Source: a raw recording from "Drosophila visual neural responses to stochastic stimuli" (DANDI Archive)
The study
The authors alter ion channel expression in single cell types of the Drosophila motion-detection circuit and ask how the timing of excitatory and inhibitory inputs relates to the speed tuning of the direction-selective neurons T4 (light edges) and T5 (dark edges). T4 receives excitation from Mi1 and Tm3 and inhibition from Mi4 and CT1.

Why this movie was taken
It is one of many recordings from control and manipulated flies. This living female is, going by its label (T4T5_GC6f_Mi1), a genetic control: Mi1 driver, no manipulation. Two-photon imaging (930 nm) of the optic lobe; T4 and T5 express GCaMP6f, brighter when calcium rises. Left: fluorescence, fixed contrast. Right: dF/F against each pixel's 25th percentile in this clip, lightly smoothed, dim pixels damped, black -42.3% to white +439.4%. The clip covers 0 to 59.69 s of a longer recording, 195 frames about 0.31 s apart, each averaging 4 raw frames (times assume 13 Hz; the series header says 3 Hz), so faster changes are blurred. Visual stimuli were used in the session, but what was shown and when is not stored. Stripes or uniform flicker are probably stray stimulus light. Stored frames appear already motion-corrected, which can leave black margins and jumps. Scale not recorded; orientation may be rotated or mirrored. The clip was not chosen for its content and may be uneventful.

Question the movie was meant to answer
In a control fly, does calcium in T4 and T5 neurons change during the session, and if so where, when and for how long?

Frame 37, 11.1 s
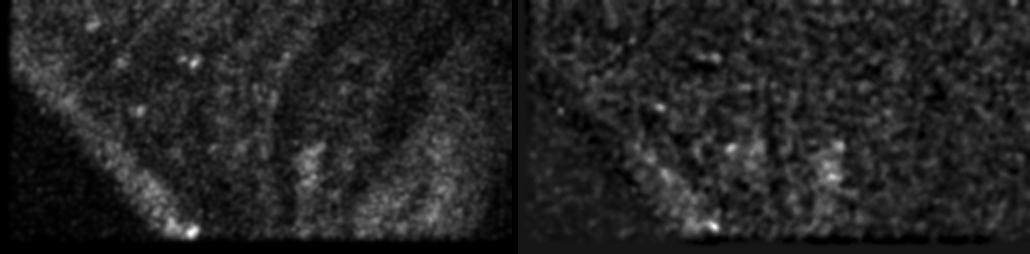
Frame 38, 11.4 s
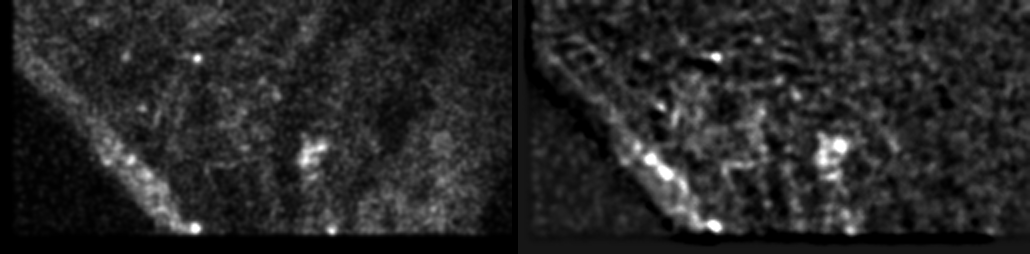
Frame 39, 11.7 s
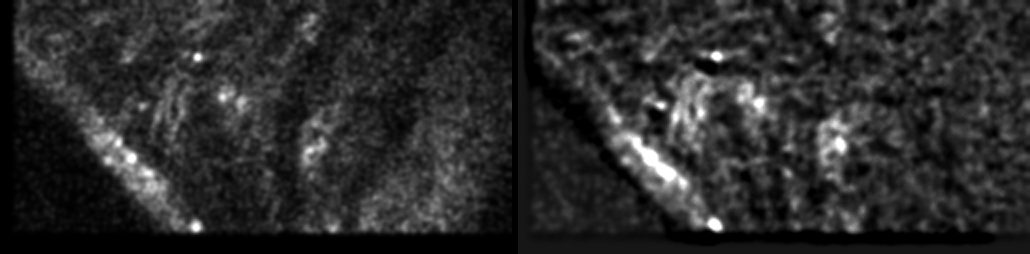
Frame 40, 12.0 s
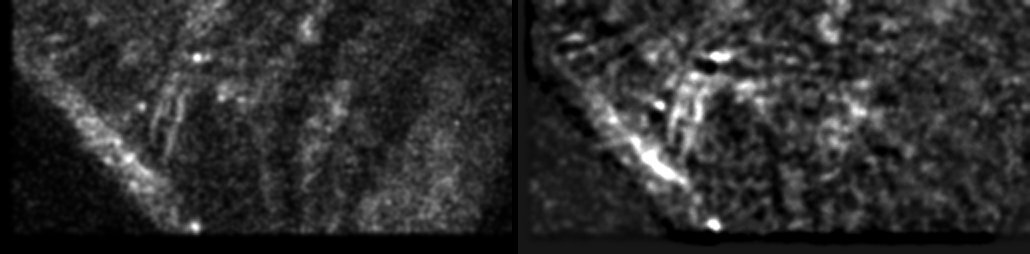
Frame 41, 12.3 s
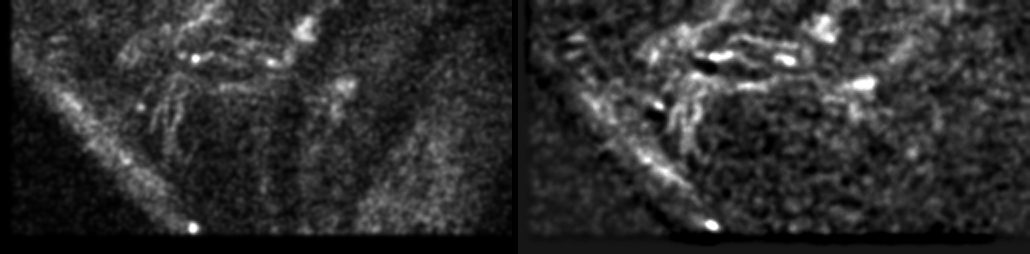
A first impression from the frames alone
The margin layer may respond only when a bright sweep coincides with brain movement. Frames: at 11.4 s a band patch sits at mid-field, the brain is displaced and the margin layer is strongly raised in beads. At 59.7 s paired patches lie at almost the same band positions, stray light is again rising, the tissue is nearly steady and the margin is near baseline. At 0.0 s the tissue is displaced with a dark rim along the margin but no sweep, and the margin is not broadly raised. Neither displacement nor a bright sweep alone reproduces the response. Knowledge: locomotion and octopamine are known to raise gain in the ON motion pathway. Inference: T4 dendrites might be boosted when the fly moves, or movement may bring an active dendritic layer into the focal plane. This weakens the simpler reading that the margin just reports bright edges, although the fifth sweep is cut off and the margin could still respond after the clip.

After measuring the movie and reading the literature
Same bright edge, but the dendrite layer stayed dark
In one fly, a thin layer of motion-sensing cell processes lit up on two passes of what looks like a bright edge while the brain was shifting, but stayed dark on one apparent repeat with less shift; in a second fly the layer lit up on all three passes, even with almost no shift, so movement is not a general requirement.

The cause cannot be settled here: there is no structural marker, no filmed behaviour, and the clip ends at the critical moment. What is seen is a count. In the main fly the strip along the tissue edge responded at 2 of 3 bright edges and 0 of 2 dark edges. The edges are inferred from stray light, and the strip is taken to be the medulla layer of T4 dendrites.

The first response is a real calcium wave. It survives registration, runs from the lower to the upper end in about 0.8 s, and leaves the upper part near 0.1 while the brain is displaced 8 px. A shifting image alone cannot do that. The second response is weaker and not a clean wave.

The miss is the interesting part. The band pattern repeats after 48 s and the last frame matches frames 38-39 with r 0.71-0.75. The lower strip stood at 1.6-2.0 the first time and 0.04-0.09 the last; half a frame of timing error would still predict over 0.6. The lobula-plate bands lost only 20-45%, while the fine fibres nearly vanished. This rests on two averaged frames. The brain was not steady then, as the first reader said, but displaced by 2.3 px, after 4.6 px just before.

The general reading, that the layer needs movement, fails in the one other fly where it could be tested. In rec_15983366 the layer responds at 3 of 3 bright edges, with rises at 0.3 to 0.6 px displacement, and hardly at dark edges despite shifts up to 12 px. Two further movies were inconclusive, and one of them has dark-edge peaks I cannot explain.

Why one pass failed is untested. I lean to a change of imaged plane (about 0.4), because strip and fibres fail together while bands persist. Against it, lobula texture and bright dots show no defocus, and at the second edge the strip is still raised at 3.9 px. Behavioural gain (0.25) and decline over repeats (0.2) remain; the three peaks do fall in order, though resting brightness fell only 5%. Movement and bright edges coincide in this movie, so their correlation proves nothing.

Gain changes with behaviour, and the need for a red marker, are known (PMC9651947). The source paper could not be opened; its record does not mention this. What is left is one missed pass in one fly. The rest of this recording would decide it: do later bright edges with a steady brain light the strip?

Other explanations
1. Behavioural or octopaminergic gain on T4. For: near all-or-none margin difference; bands also 20-45% lower at ON3; state modulation of the ON pathway is published; no defocus detected. Against: bands change far less than the margin; rec_15983366 responds at 0.3-0.6 px; behaviour not recorded, and a still brain need not mean a quiescent fly. About 0.25.
2. Decline over repeats (adaptation, bleaching, slow drift). For: 1.38, 0.81, 0.12 in order, n = 3; resting lobula -13% and lower margin -5% from 5-8 s to 52-56 s. Against: baseline loss far too small; rec_15983366 upper margin keeps 0.63-1.26 of ON1 at ON3 at 48 s lag. About 0.2.
3. ON3 is a different stimulus or the margin would respond late. For: stimulus not stored; clip ends at f195. Against: band match r 0.71-0.75, and rec_15983366 bands repeat too (r up to 0.86). About 0.12.
4. Pure displacement artefact of unregistered dF/F. It makes the dark rim and bright inner edge in the right panel; excluded as main cause by registration, best-offset measurement and the ON1 wave. Under 0.05.
Confound: in the main movie mean displacement is 5.4 and 3.5 px at ON1, ON2 against 1.4, 1.1 at OFF and 1.2 at rest, so margin-displacement r = 0.82 cannot show cause.

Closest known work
Nearest opened: PMC9651947 (passages read). Same: trial-to-trial gain in fly visual neurons tested against walking, with a red marker to exclude brain motion; it cites Strother et al. 2018 and others for gain changes in motion pathways. Differs: optic glomeruli, suppression by walking, behaviour recorded.
PMC4331282 (passages read): T4/T5 responses alike across medulla, lobula and lobula plate, and lobula-plate T4/T5 responses unchanged by odour. Differs: odour, no movement; it does not predict a margin-only loss.
PMC13211874 (passages read): T4/T5 imaging with ON and OFF edges; no movement gating in the passages read.
PMC7318612 (abstract only): z-motion artefacts in two-photon imaging of behaving mice and correction with an anatomical channel; same confound.
PMC5582866 (abstract only): T4 responds to moving brightness increments.
Strother et al. 2018 PNAS, "Behavioral state modulates the ON visual motion pathway of Drosophila": not available under the id tried (PMC5776785, from memory); seen only as a citation.
Left as new: one pass, in one fly, where margin and fibres failed while lobula-plate bands still responded; cause unknown.

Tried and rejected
Display artefact of unregistered per-pixel dF/F: registered, unregistered and best-offset measures all keep the ON1-ON3 difference. Registration driven by activity: a separately tracked static dot moves the same way. Defocus: no change in dots or lobula texture, but bright dots may be near saturation and dim ones are noisy, so weak. Stray light: range 0.011-0.037 against margin F0 0.154, subtracted. Averaging and excerpting: 4-frame averaging can blur the margin during movement and lower it, not create a rise confined to part of the strip, and could not hide 1.6 at 2.3 px; but the excerpt ends just at the critical phase, so a delayed response is possible; the single plane cannot exclude z-shift. Off-edge peaks in rec_15982330 at 27.7 and 56.0 s and dark-edge peaks in rec_15982761 (1.42, 1.25) run against an ON-only margin if those strips are the same layer; identity unsure, not explained.

